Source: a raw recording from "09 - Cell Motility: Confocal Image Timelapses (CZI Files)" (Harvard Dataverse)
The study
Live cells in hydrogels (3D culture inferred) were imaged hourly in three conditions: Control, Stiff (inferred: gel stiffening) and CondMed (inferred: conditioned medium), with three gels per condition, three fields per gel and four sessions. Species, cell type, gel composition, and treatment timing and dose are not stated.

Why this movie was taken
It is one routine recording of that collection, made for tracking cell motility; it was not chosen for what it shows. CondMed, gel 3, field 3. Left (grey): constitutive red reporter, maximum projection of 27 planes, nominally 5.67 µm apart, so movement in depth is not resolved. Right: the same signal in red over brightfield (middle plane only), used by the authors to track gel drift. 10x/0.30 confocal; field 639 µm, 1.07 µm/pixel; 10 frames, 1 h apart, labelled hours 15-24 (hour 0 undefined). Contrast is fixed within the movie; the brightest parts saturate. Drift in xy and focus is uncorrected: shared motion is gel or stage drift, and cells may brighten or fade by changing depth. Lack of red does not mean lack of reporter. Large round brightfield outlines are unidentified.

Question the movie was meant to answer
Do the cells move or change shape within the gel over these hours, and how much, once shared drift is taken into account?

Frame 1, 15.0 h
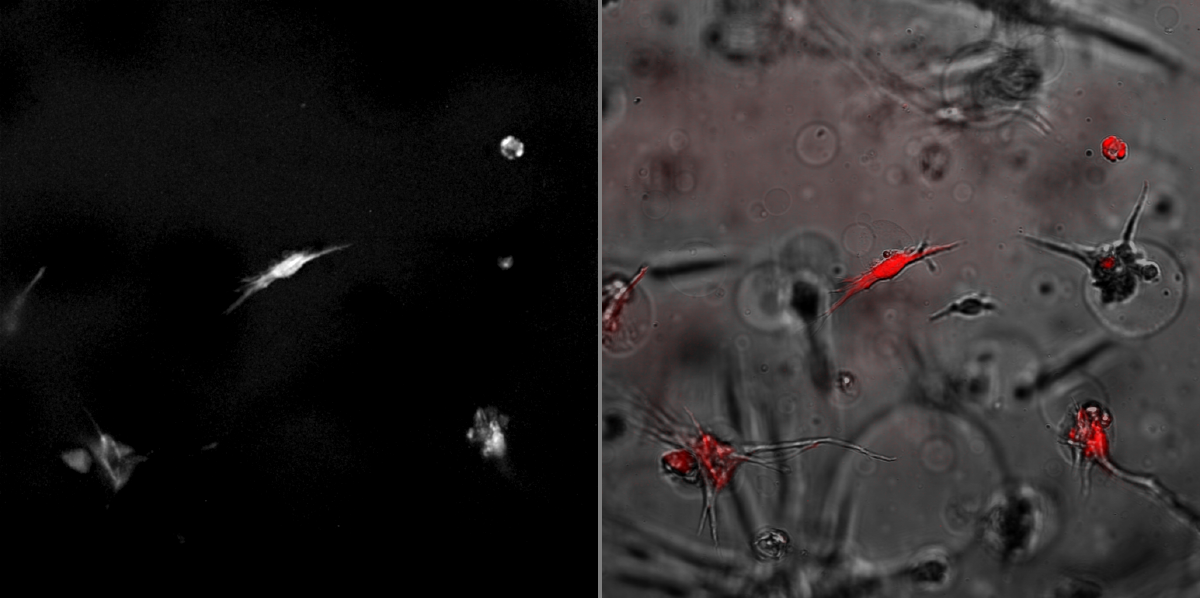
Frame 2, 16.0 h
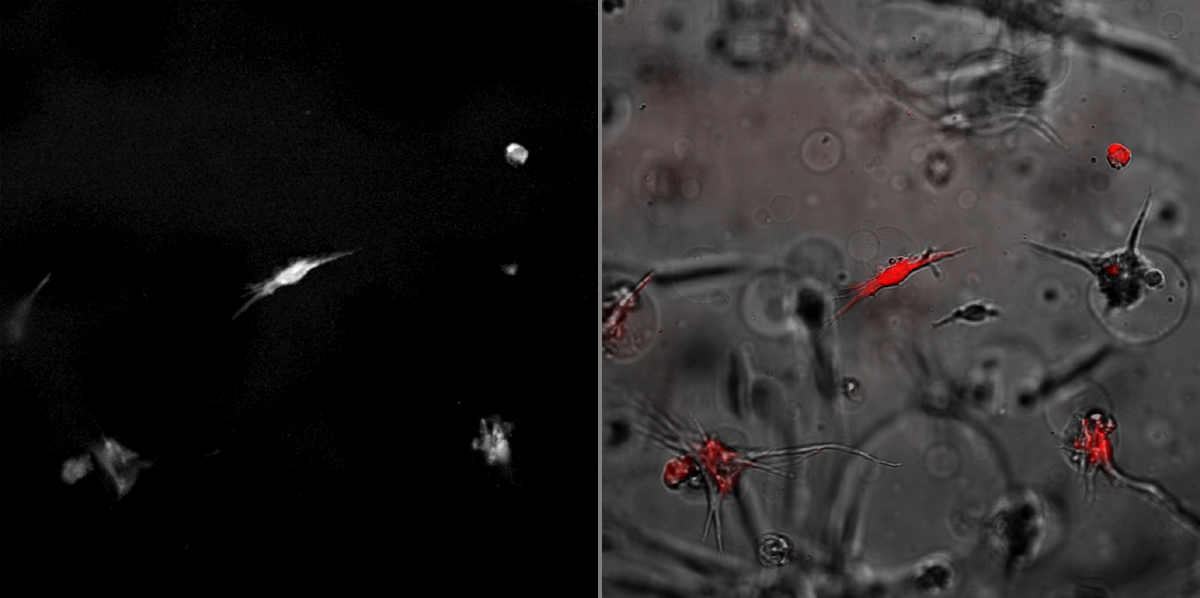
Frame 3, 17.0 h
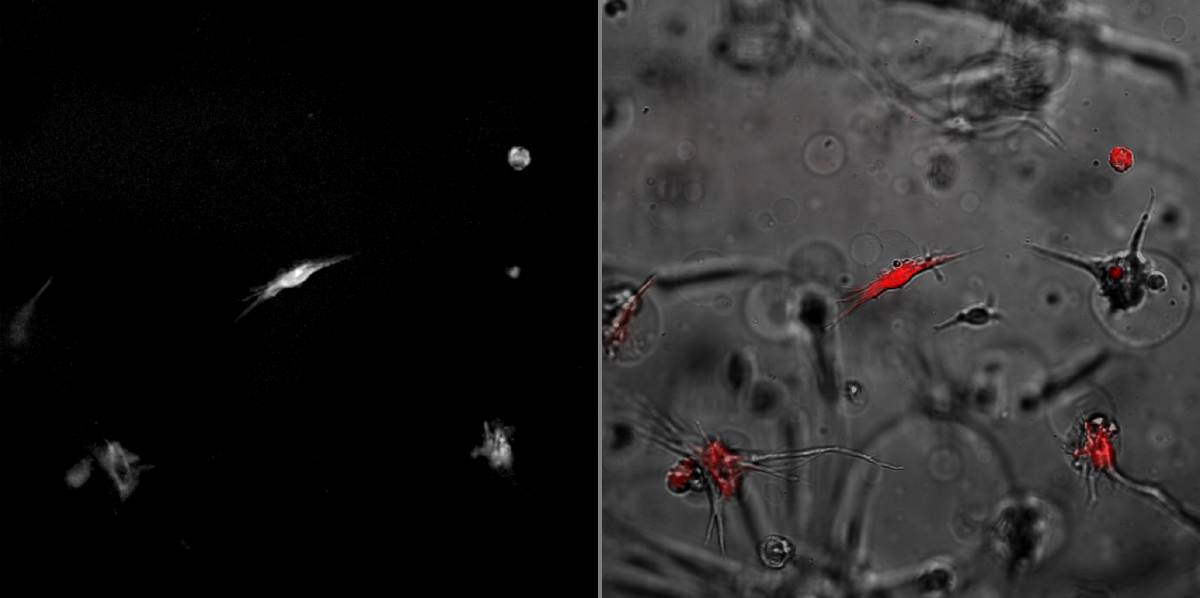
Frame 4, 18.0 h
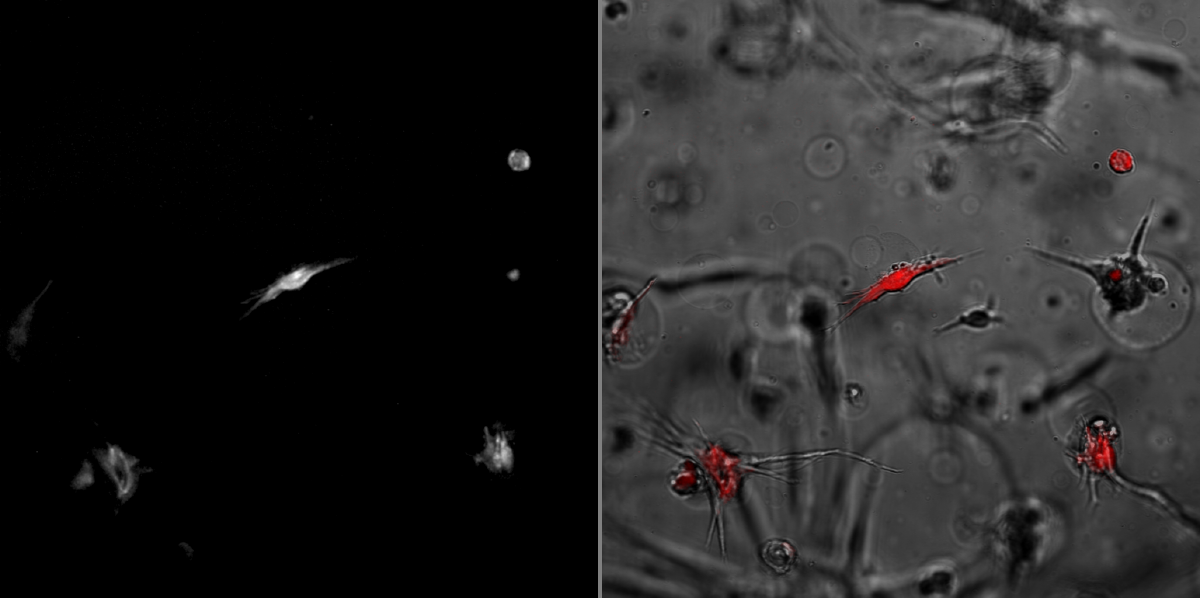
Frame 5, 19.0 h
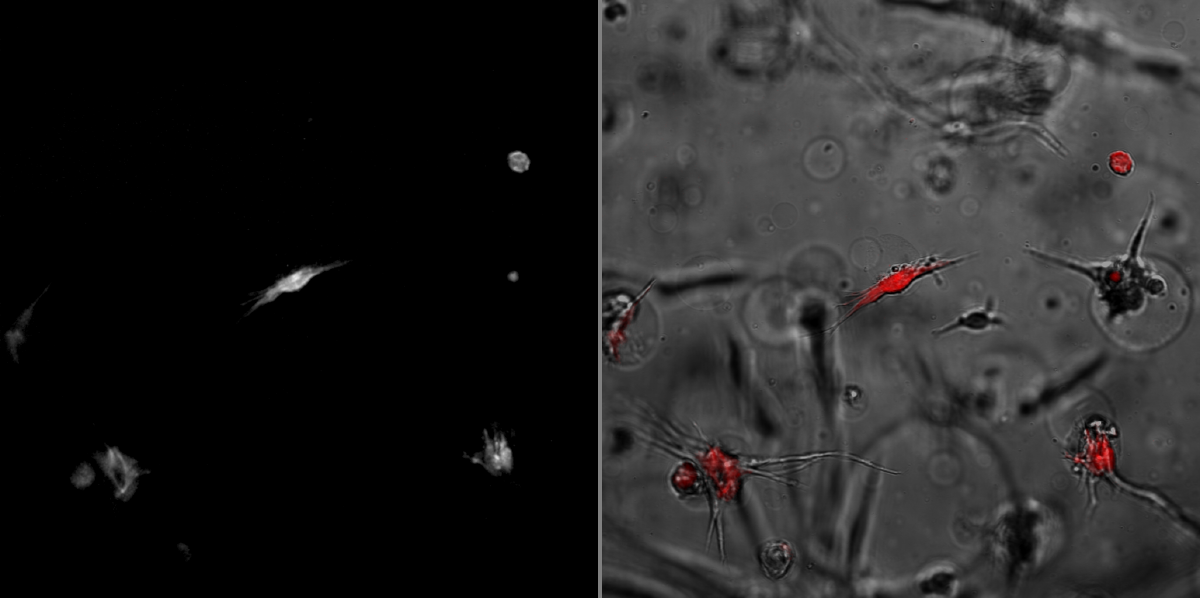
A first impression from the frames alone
One cell contracts, shifts, then extends at each end in turn, while every reporter-bright cell stays anchored. Frames: the streak shortens and its centre moves away from the cluster from 15 to 18 h. From 19 h it re-elongates, extending its far end until about 22 h and its near end at 23-24 h, finishing at more than twice its starting length. Knowledge: elongation, translocation and rear release make up a mesenchymal migration cycle. Inference: a motile or bipolar-searching state coexists with anchored cells in one gel, and tracking by reporter would miss it. Depth change or tilt could produce part of this.

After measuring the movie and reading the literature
A cell out of focus shortens, shifts, then stretches
In one hydrogel movie, a blurred object without visible red, probably a cell, shortens, moves about 50 µm and then stretches to about 150 µm, while a second dark body that the first reader did not mention appears beside it and vanishes, so one cell acting alone is not proven.

What cannot be tested comes first: one blurred brightfield plane an hour, with no nuclear or membrane marker, cannot show that this is one cell throughout or measure its length in depth. One check that could be run, conservation of the silhouette, went against a single unchanged object: area rises from 740 to 1602 px and summed darkness from 326 to 872, with a jump between 20 and 21 h.

The event itself, one streak in one movie, is there. After shared drift is removed the streak shortens from about 70-90 to 40-45 µm between 15 and 17 h (thresholds 0.65-0.75), its centre moves about 49 µm by 18 h, and it then extends at its far end until 22 h and at its near end at 23-24 h, reaching about 150-160 µm. The claim of more than twice the starting length depends on the threshold (ratio 1.3 to 2.2). Four reporter-bright objects shift by 1.2-8.0 µm, up to 10.9 µm with another threshold; not every one was measured.

The reader did not mention a second dark body beside the streak from 16 to 20 h. It vanishes just as the streak's area jumps. It may be a neighbour arriving from a lower streak present at 15 h, a lobe that rejoins, or a daughter after an unseen division; division is not favoured because both bodies become rounder after 16 h.

Could the imaging have produced it? Global drift, haze and focus do not: the haze is alike in six movies, one particle keeps its ring and static blurred objects keep their length. The brightfield is a single plane, not a projection, so tilt or depth change of the cell could produce part of it; edges are weaker at 17-18 h. Neighbouring blurred streaks change too, at different times and in different directions, so the cell is not unique.

Of five other movies, one shows a measured similar change, in the opposite order (45 to 98 to 49 µm). A second shows advancing tips by eye only. Nothing comparable was found in the other three, which does not establish a treatment effect.

Retraction, extension and split protrusions in hydrogels are documented with better sampling (PMC3857815), and elongated division in 3D matrix also (PMC4872764). The record reports no behaviour and no paper was found. The most probable reading, about 0.5, is ordinary 3D motility. That red-only tracking misses motile cells is untested.

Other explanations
1. Two-body event, ~0.2: the second body comes from the lower streak already present at 15 h or is a lobe of the same cell, and overlaps or rejoins the streak at 20-21 h. For: 810+601=1411 px before against 1279-1368 px after. Against: no frame shows contact; it could equally have left the focus.
2. Division between 15 and 16 h, ~0.15. For: one streak, then two bodies of similar area at 17 h (639 and 598 px), centres separating from ~33 to ~60 µm by 19 h. Against: the streak is still 71 µm at 16 h and both bodies become rounder later; no rounded mother seen; another streak was already there at 15 h.
3. Tilt or depth change of a cell, ~0.12 as main cause. For: weaker edges at 17-18 h and larger area and darkness later; neighbouring streaks also change (46 to 126 µm; 141 to 183 µm; 101 to 128 then 87 µm), which is in part the reader's own refuting condition. Against: these neighbours change at different times and in different directions.
4. Global drift, focus, haze or display effect, ~0.03.

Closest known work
Nearest opened: PMC3857815 (passages): HT-1080 cells and dermal fibroblasts in degradable PEG gels, with rear retraction and front extension, cell body contraction, split protrusions that retract or move independently, and migrating daughters. Same: every element seen here. Differs: 10-15 min frames, known cells and gel, many cells. Nothing is left as new except the unresolved second body in this one recording.
PMC4872764 (passages opened): elongated division in 3D collagen, >75% of HT1080 divisions; relevant to the division rival, but shown there with a chromatin marker.
PMC9980292 (passages opened): lung fibroblasts in synthetic hydrogel with conditioned medium; related condition, not shown to be the source.
PMC6863396 (abstract only): mechanism of rear retraction in 3D matrix.

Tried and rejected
Haze as a depth gauge: lowest when the streak is shortest, but the same in 6 of 6 movies. Ring tracking of two further particles failed because cells pass over them. Temporal-variation maps (10%, 8%, 15%, 26% in CondMed; 0.7% Control; 2.2% Stiff) mix density, focus and motion, so they are not used as a condition effect. Automatic tracking of blurred streaks swaps objects, including the main streak at 24 h in one run (37 µm). Automatic red-object tracking in other movies loses or merges objects (many 'lost', jumps up to 45.7 µm), so anchoring was not tested across movies.

